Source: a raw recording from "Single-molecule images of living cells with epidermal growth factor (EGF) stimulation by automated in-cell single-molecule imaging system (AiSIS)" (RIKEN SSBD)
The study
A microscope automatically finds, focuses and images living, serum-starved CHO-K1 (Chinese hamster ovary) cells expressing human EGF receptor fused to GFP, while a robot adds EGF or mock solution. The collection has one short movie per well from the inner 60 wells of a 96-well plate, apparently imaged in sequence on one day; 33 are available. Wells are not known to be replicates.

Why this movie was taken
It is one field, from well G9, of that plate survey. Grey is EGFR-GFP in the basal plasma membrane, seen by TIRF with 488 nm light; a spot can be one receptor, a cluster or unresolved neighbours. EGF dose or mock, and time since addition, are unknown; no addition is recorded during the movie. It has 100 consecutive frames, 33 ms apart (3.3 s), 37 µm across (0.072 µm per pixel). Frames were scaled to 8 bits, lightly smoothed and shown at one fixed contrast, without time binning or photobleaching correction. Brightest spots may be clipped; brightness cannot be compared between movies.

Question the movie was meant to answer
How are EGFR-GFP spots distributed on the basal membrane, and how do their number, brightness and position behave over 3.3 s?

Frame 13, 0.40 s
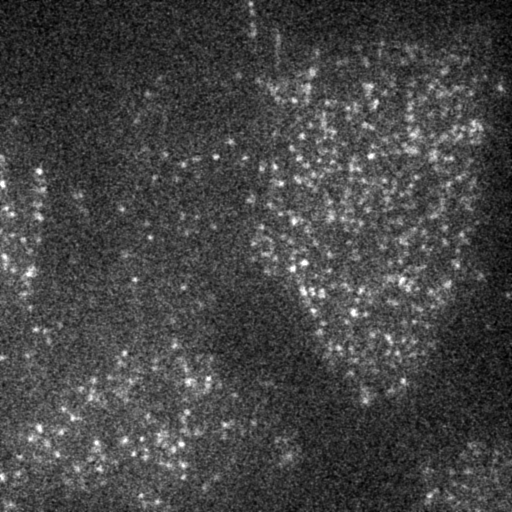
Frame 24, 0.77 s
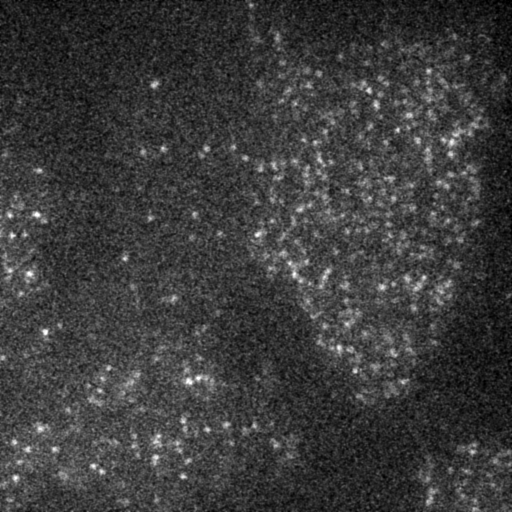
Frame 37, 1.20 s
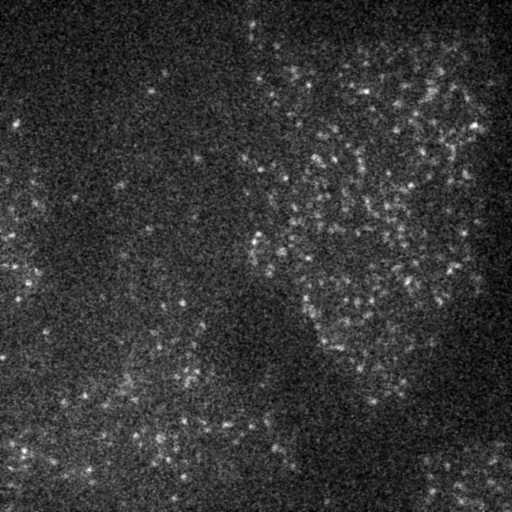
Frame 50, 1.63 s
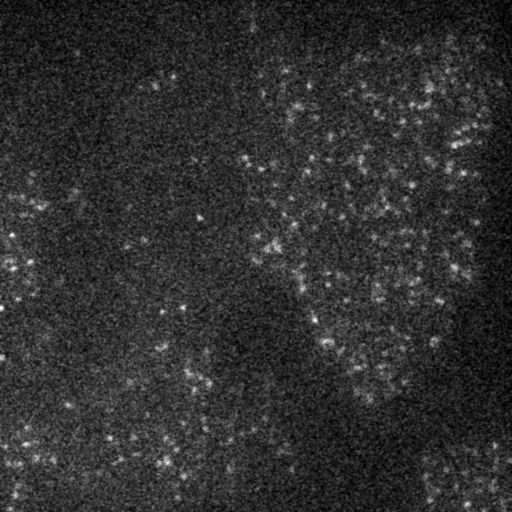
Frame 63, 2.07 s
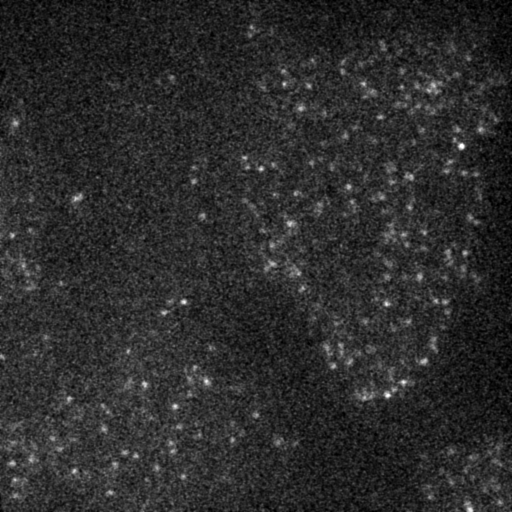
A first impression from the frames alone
A fixed EGFR site keeps its brightness for about 3 s while its surroundings bleach. Seen in the frames and notes: a spot stays within about 0.1 µm from about 0.2 s to the end with no lasting fall in brightness. From about 2.2 s it often has a bright neighbour roughly 1 µm away. Inference: receptors may exchange at a coated pit, adhesion or cell contact, or this may be one unusually stable fluorophore. A defective camera pixel seems less likely because the spot is not reported from the first frames, but it is not excluded.

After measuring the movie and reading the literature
One still receptor spot that outlasted bleaching
In one movie, one glowing receptor spot at a cell edge stays still and about equally bright for roughly 3.2 of 3.3 seconds while its surroundings fade, as expected if one or two stationary tagged receptors simply had not yet bleached.

What could not be tested comes first. The movie ends before this spot goes out, one-GFP brightness is not calibrated, and no structural marker or second well was available. The claim concerns 1 spot in 1 movie.

The observation is real. At the left edge of the crowded cell a spot switches on at frames 3-4 and stays to frame 100. Step fitting finds one level in frames 5-100, and 0 of 96 frames are dark or doubled, while the background under it falls from 77 to 46. It has normal optical width and is absent in frames 1-2, so a bad pixel is very unlikely. It is visible in individual frames and therefore not made by projection or averaging. Smoothing widens every spot, and the lag-1 correlation blurs switches over about two frames. Clipping is confined to frames 5-6.

A steady spot amid fading suggests refilling, but single emitters behave this way by default: tissue-wide fading is many molecules switching off, each staying bright until it does. Of 19 immobile tracks of at least 30 frames that end in the movie, 12 hold one level and then drop, including a neighbour 1.4 µm away at about the same brightness. Lasting to the end is common too: 6 of 57 early immobile tracks do so, and roughly 21-41% of ensemble light remains.

Several measurements go against the simplest form of this. Seven of the 19 tracks are not clean drops, some with changes of about 36-56 units, and clean levels range from 54 to 150. The target, near 140, may therefore be two dimmer fluorophores; exactly one is about 70% likely. Two of the 12 clean sites light up again later. The target's first frames are brighter (170) and an early block is offset by 28 nm, which fits a passing neighbour but permits an early swap.

Exchange predicts dark or doubled episodes. Inserted halvings and doublings were all detected, and none occurs in the real trace. In a simple simulation, seamless exchange arose in at most 0.2% of runs; ordered replacement was not modelled, and slow exchange without an event would look identical.

Seen: a fixed, level spot. Untested: its cause. The nearest opened paper, from the same group, already reports immobile EGFR-GFP with and without EGF (PMC6076334), and another links immobile EGFR to clathrin-coated pits (PMC4648588). A pit, an adhesion or the glass could hold this one. Nothing new remains beyond one example. A longer recording ending in one or two drops would count its fluorophores.

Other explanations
1. Exchanging site (pit, adhesion, contact): about 6%. For: immobile EGFR in coated pits is known; 2 of 12 other sites light again; the early offset. Against: 0 of 96 frames dark or doubled. In a simple simulation 94-100% of exchange runs showed an excursion and at most 0.2% were seamless after at least one event. Limits: the model is mine, omits noise and ordered replacement, and in 0-6% of runs simply had no event, which is indistinguishable from a non-exchanging spot. In the fastest, sparsest setting seamless (0.07%) and no-event (0.17%) runs were comparably rare. A receptor merely held in a pit is not this rival.

2. Two fluorophores, or one plus a dark partner: about 20%, included in the 88%. A two-GFP spot would need both to survive; a dark partner is invisible here.

3. Fluorescent debris or GFP on the glass: about 5%. For: very low jitter, cell edge. Against: switches on at frames 3-4 and has receptor-like brightness. Not testable with one channel.

4. Pixel defect or display artefact: about 1%. Against: absent in frames 1-2, optical width 1.9-2.0 px, background under it fades. The check at the same pixel in other wells could not be run.

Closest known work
Nearest: PMC6076334 (opened, passages). Same system, immobile EGFR-GFP state, brightness-based oligomer size. Differs: population statistics, no individual persistent site. What is left as new: nothing beyond one individual example.

PMC4648588 (opened, passages): EGFR alternates between free, confined and immobile states, with an immobile lifetime of about 1 s, and aggregates when immobile in clathrin-coated pits; it treats loss of total intensity as exponential fluorophore lifetime. Differs: Cy3 label, other cells, pit marker. The stay of 3.2 s here is longer than that mean but is one case selected for lasting.

PMC6481046 (opened, passages; review): step-like traces and single-step bleaching are characteristic of single molecules in EGFR tracking. Differs: the final step is missing here.

PMC10170156 (opened, passages): mobile, confined and immobile EGFR with and without EGF; other labels.

PMC6650801 (search abstract only, not opened): EGFR-eGFP stalls on activation in CHO cells.

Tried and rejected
- Hidden fading: no slope and no step after onset.
- Saturation making the trace flat: around the spot the display maximum reaches 255 only in frames 5-6 and otherwise stays at or below 234, so clipping cannot explain the level.
- Hot pixel: rejected by width and absence in frames 1-2.
- N hopping to N2: rejected, both visible in frames 63-66.
- Uniqueness: rejected by a search giving 217 immobile tracks, which recovered the target and step controls. It counted the target from frame 1, so track starts can be wrong by a few frames.
- Immobile-track lifetime varies from 0.39 to 1.63 s with the minimum length counted, and immobile tracks end by movement as well, so it was not used as a bleaching time. Those same fits would predict 0.03-14% lasting 97 frames, so the survival argument rests on the direct count and ensemble decay instead.
- Possible re-use of a site at (186,370) depended on the detection threshold and its trace fits one level.

